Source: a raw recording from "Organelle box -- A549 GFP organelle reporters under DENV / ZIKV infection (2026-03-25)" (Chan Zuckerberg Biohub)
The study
Live A549 human lung adenocarcinoma cells, each well carrying one GFP-tagged organelle marker, were imaged in 3D every 6 h on a spinning-disk confocal in Dengue-infected, Zika-infected and two uninfected wells.

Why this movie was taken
It is one of 9 Dengue fields with this marker, all from well C4, in a collection comparing organelle reporters across conditions; it was not chosen for what it shows. Left: GFP-tagged SLC3A2, a plasma membrane marker, as a maximum projection that may not span the cells' whole depth (gamma 0.7, fixed contrast; brightest parts can saturate). Right: label-free phase reconstructed from brightfield, one plane. Scale 0.353 µm per pixel. Only 4 frames, at 0, 6, 12 and 18 h after the first; filming began a few hours after virus was added (exact delay and dose not given). No channel reports which cells are infected. Cells can move, divide or detach unseen between frames. Bleaching, drift and focus are uncorrected; fields of one well may overlap and are not independent replicates.

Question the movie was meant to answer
Do the distribution or brightness of SLC3A2-GFP, and the shape, number or arrangement of the cells, change over 18 h in a Dengue-infected well, and does any change differ from uninfected or Zika-infected wells?

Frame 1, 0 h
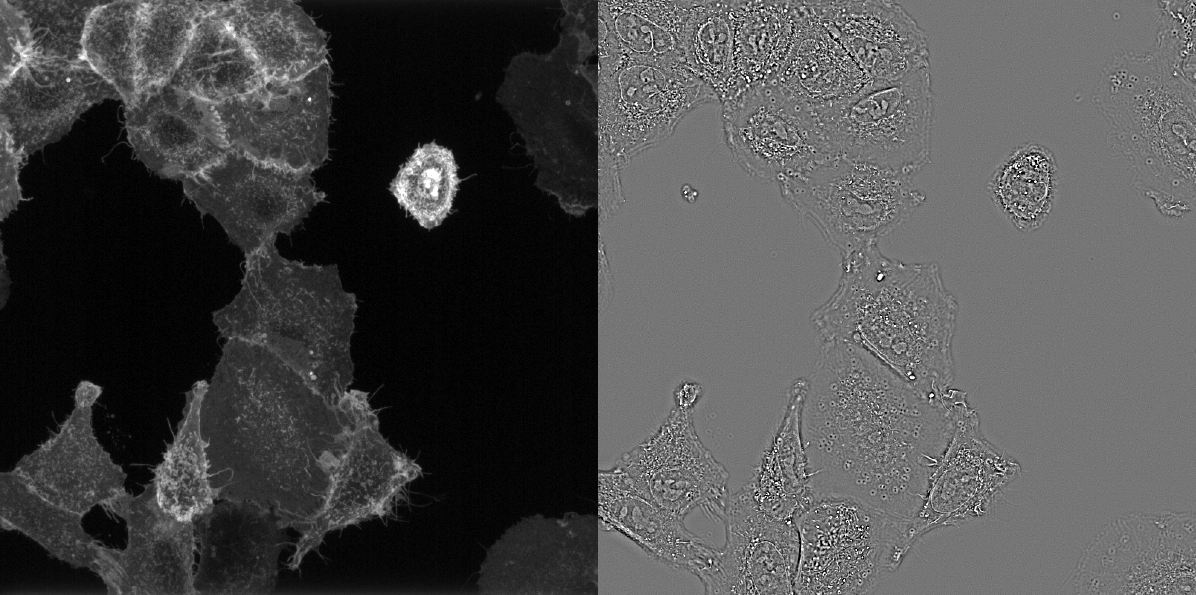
These A549 lung epithelial cells carry GFP on SLC3A2 (CD98 heavy chain), a single-pass glycoprotein that, in other work, escorts amino acid transporters such as LAT1 and xCT to the surface and binds β-integrins, linking nutrient uptake to adhesion. Dengue virus enters by endocytosis and replicates on ER membranes, so any effect on this surface reporter would probably be indirect, through protein synthesis and trafficking, stress or loss of adhesion.

The population is subconfluent and mostly well attached: cells form a packed island joined by a chain of spread cells to a looser group, and phase shows many intact nuclei with nucleoli. SLC3A2 marks the whole surface, including short curved ridges that are probably microvilli, and fine filopodia or retraction fibres at free edges. It looks stronger at cell contacts, where two membranes meet and stand upright, so projection alone could add signal there.

Broad, thin cells are dim, while narrower cells are brighter and more densely ridged. One isolated, compact cell is brightest, with a strong central signal; folded membrane, greater height, higher expression or an internal pool could each explain it. Cell shape therefore already varies widely, and neither this cell nor any other can be called infected.

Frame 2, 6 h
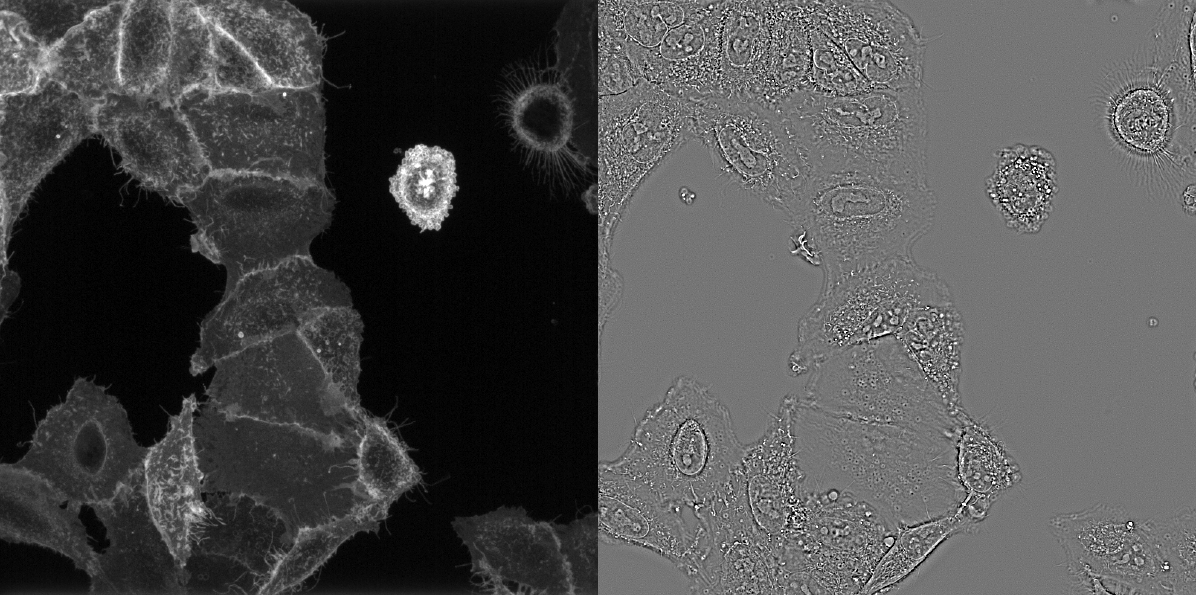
The epithelial cells are still attached and motile, and they have tightened their contacts. The narrow bridge joining the island to the looser group is now a broad cell-cell border, and SLC3A2 outlines straighter, more continuous junctions. These could gain signal simply because two upright membranes meet there. Filopodia or retraction fibres persist at free edges, so the surface pool shows no obvious loss or internalisation across the population.

Near the isolated cell, a cell has rounded up and is held by a halo of radial retraction fibres. That fits mitotic rounding, in which cells release most adhesions but keep thin tethers, though no chromosomes are resolved and early detachment is possible. Its dark centre probably means its top lies above the imaged depth.

The isolated bright cell has stayed put, but its edge is now lobed and phase shows coarse granules without a clear nucleus. Blebbing and stress or death are plausible, whether from infection or not. A new border crosses the region of the broad, thin cell; division or a neighbour's migration could explain it.

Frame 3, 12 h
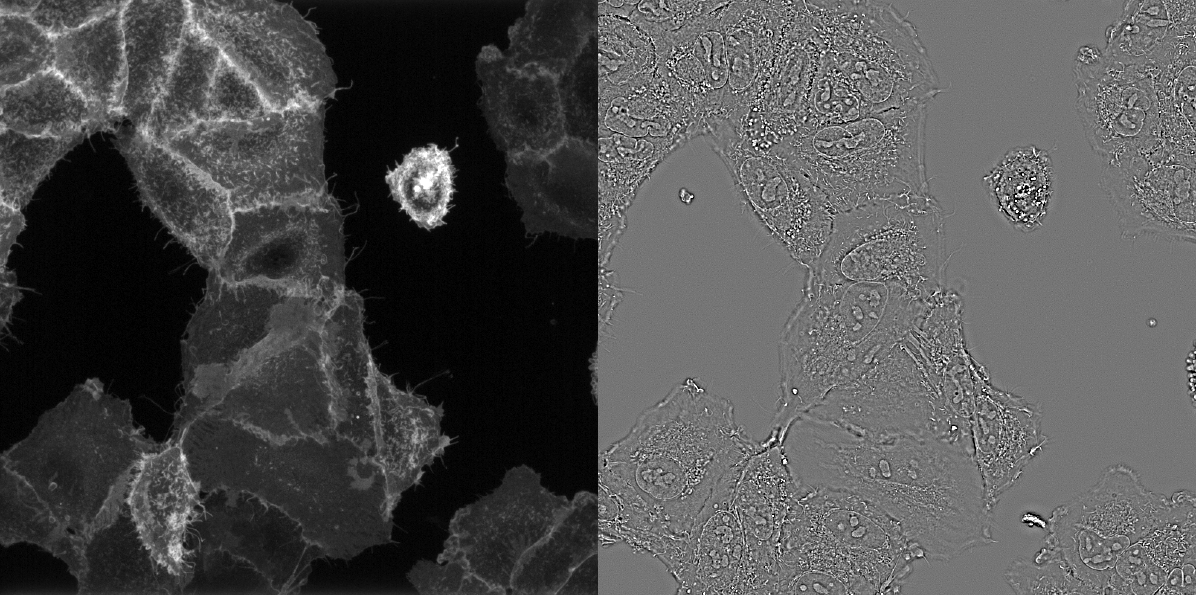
The epithelial cells are still spreading and exchanging neighbours: they cover about 63% of the field, up from 55%, with no population-wide loss of surface SLC3A2. In the bridge, two cells have pushed thin lamellae over or under each other: the sharp line between them has become a broad, even band, nearly as bright as the two neighbouring single sheets added together, so stacked membranes can explain it without new protein. The neighbouring cell has narrowed and lengthened. In the packed island, mean SLC3A2 signal is about a tenth higher, with strong contacts and microvillus-like ridges, perhaps because the cells are more crowded and taller.

The rounded cell is gone, and flat, joined cells with intact nuclei occupy its area. Division and respreading would explain this and favour mitosis, but the exit was not filmed and neighbours may have moved in.

The isolated bright cell persists at unchanged size, about 24 by 30 µm, with pointed projections replacing rounded lobes and a still-bright centre. Its edge has therefore switched from bleb-like to spiky without net shrinkage or disintegration. Stress remains possible, but infection cannot be assigned as the cause.

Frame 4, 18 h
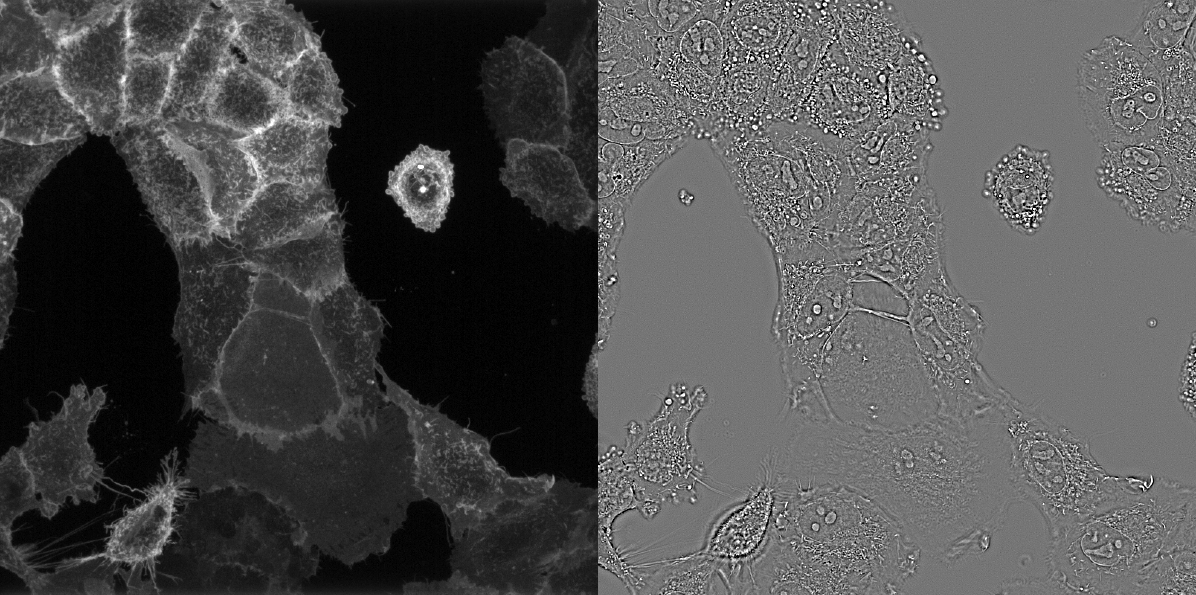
The epithelial cells have stopped gaining ground, and several are retracting and blebbing while others make new links. Cover stays near 63% of the field. At the foot of the bridge, the narrow, ridged cell and its broad neighbour have shrunk apart, still joined by thin SLC3A2-positive tethers, probably retraction fibres; a longer bundle ties the ridged cell to another cell at the field's edge. Contraction or weakened adhesion could explain this. On the other side, an elongated cell now links the bridge to the next group.

Within the bridge, the thin compartment already bordered at 6 and 12 h has become larger and rounder, with a smaller sheet beside it. Its signal is only about half that of the overlapping lamellae at its rim, so it is probably one thin cell or lamella, not stacked cells; no clear nucleus shows.

The packed island has lost the flat lamella along its outer margin and is divided into smaller profiles. Coarse round bodies line that margin, the shrunken neighbour and the pair near the isolated cell. SLC3A2 outlines similar rounded lobes there, so many are probably membrane blebs; bodies inside cells could be vacuoles or droplets. Stress or contractility could drive blebbing, and nothing here identifies infection.

The isolated cell keeps its size and shape, but its edge is lobed again and its broad central signal has collapsed to a few bright spots, with average central brightness down by more than half. Surface membrane unfolding, loss of an internal pool or a change in height could explain this. SLC3A2 otherwise stays at the surface.

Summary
SLC3A2 (CD98 heavy chain) sits in the plasma membrane, where, in other work, it supports amino acid transport and integrin signalling (PMC10562705). The reporter therefore traces the surface, protrusions and contacts of these A549 cells, while phase shows nuclei and granules. At 0 h, a packed island joined a looser group through a narrow bridge of spread cells. By 6 h the bridge had broadened and its contacts had straightened, and a cell near the isolated bright cell had rounded up on radial retraction fibres. By 12 h flat, joined cells occupied that area, consistent with mitosis and respreading, though neither was filmed. Lamellae had overlapped in the bridge, adding signal without necessarily adding protein. Cell cover rose from 49% to 63% of the field by 12 h, then stopped. By 18 h the island was divided into smaller profiles, an elongated cell formed a new link, cells at the bridge's foot had retracted on long tethers, and bleb-like bodies lined several cell edges. One isolated bright cell kept its size and place, but lost most of its bright central signal at 18 h. Surface labelling persisted in most cells.

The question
The movie answers partly. Cell shape and arrangement clearly change: the bridge widens and reorganises (0 to 12 h), the island becomes more crowded (12 and 18 h), and cells retract and bleb (18 h). Cell number in the island probably rises, but division and entry cannot be separated. SLC3A2 stays mainly at the surface, and its mean signal over cell-covered area is nearly flat (about 4% lower at 18 h than at 0 h); the island brightens by about a tenth, which height and overlap could explain.

Five other fields give a limited comparison. Between 12 and 18 h, cover stalled here and in a second Dengue field, but kept rising by 9 to 11 percentage points in three uninfected fields and by about 5 in one Zika field. Bright round bodies at cell edges roughly tripled or more in both Dengue fields and rose little or fell in the others, although blebbing cells also occur in uninfected and Zika fields. SLC3A2 brightness showed no shared Dengue pattern: it fell slightly here and rose in the other Dengue field. Late retraction and blebbing are therefore candidate Dengue effects, not established ones: there is one Dengue well, fields may overlap, starting densities differ, focus could affect the bodies, and no marker identifies infected cells.

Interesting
1. The large, thin bridge cell stays dim, and phase suggests several nuclei or large nucleoli at 12 and 18 h. It could be polyploid or multinucleate, with reporter spread over more membrane. Confidence is low; DNA staining and integrated GFP per cell would test it.

2. A smooth compartment without a clear nucleus is bordered off in the bridge from 6 h and is larger and rounder at 18 h, when a smaller one lies beside it. Its signal is only slightly above that of the thin cell and well below that of overlaps. It could be a separate thin cell whose nucleus is out of the phase plane, or a neighbour's lamella. Confidence is moderate that it is a single thin sheet, low about its owner. Mosaic membrane labelling with frequent z-stacks would show it.

3. The isolated cell's edge alternates between spiky (0 and 12 h) and bleb-like (6 and 18 h) at constant area, and its bright centre shrinks to a few spots at 18 h. Folded membrane flattening out, turnover of internalised SLC3A2 or stress without rapid death could explain this. Confidence is low. Surface antibody on unpermeabilised cells, LAMP1 co-labelling, a viability dye and staining for Dengue NS3 would separate these.

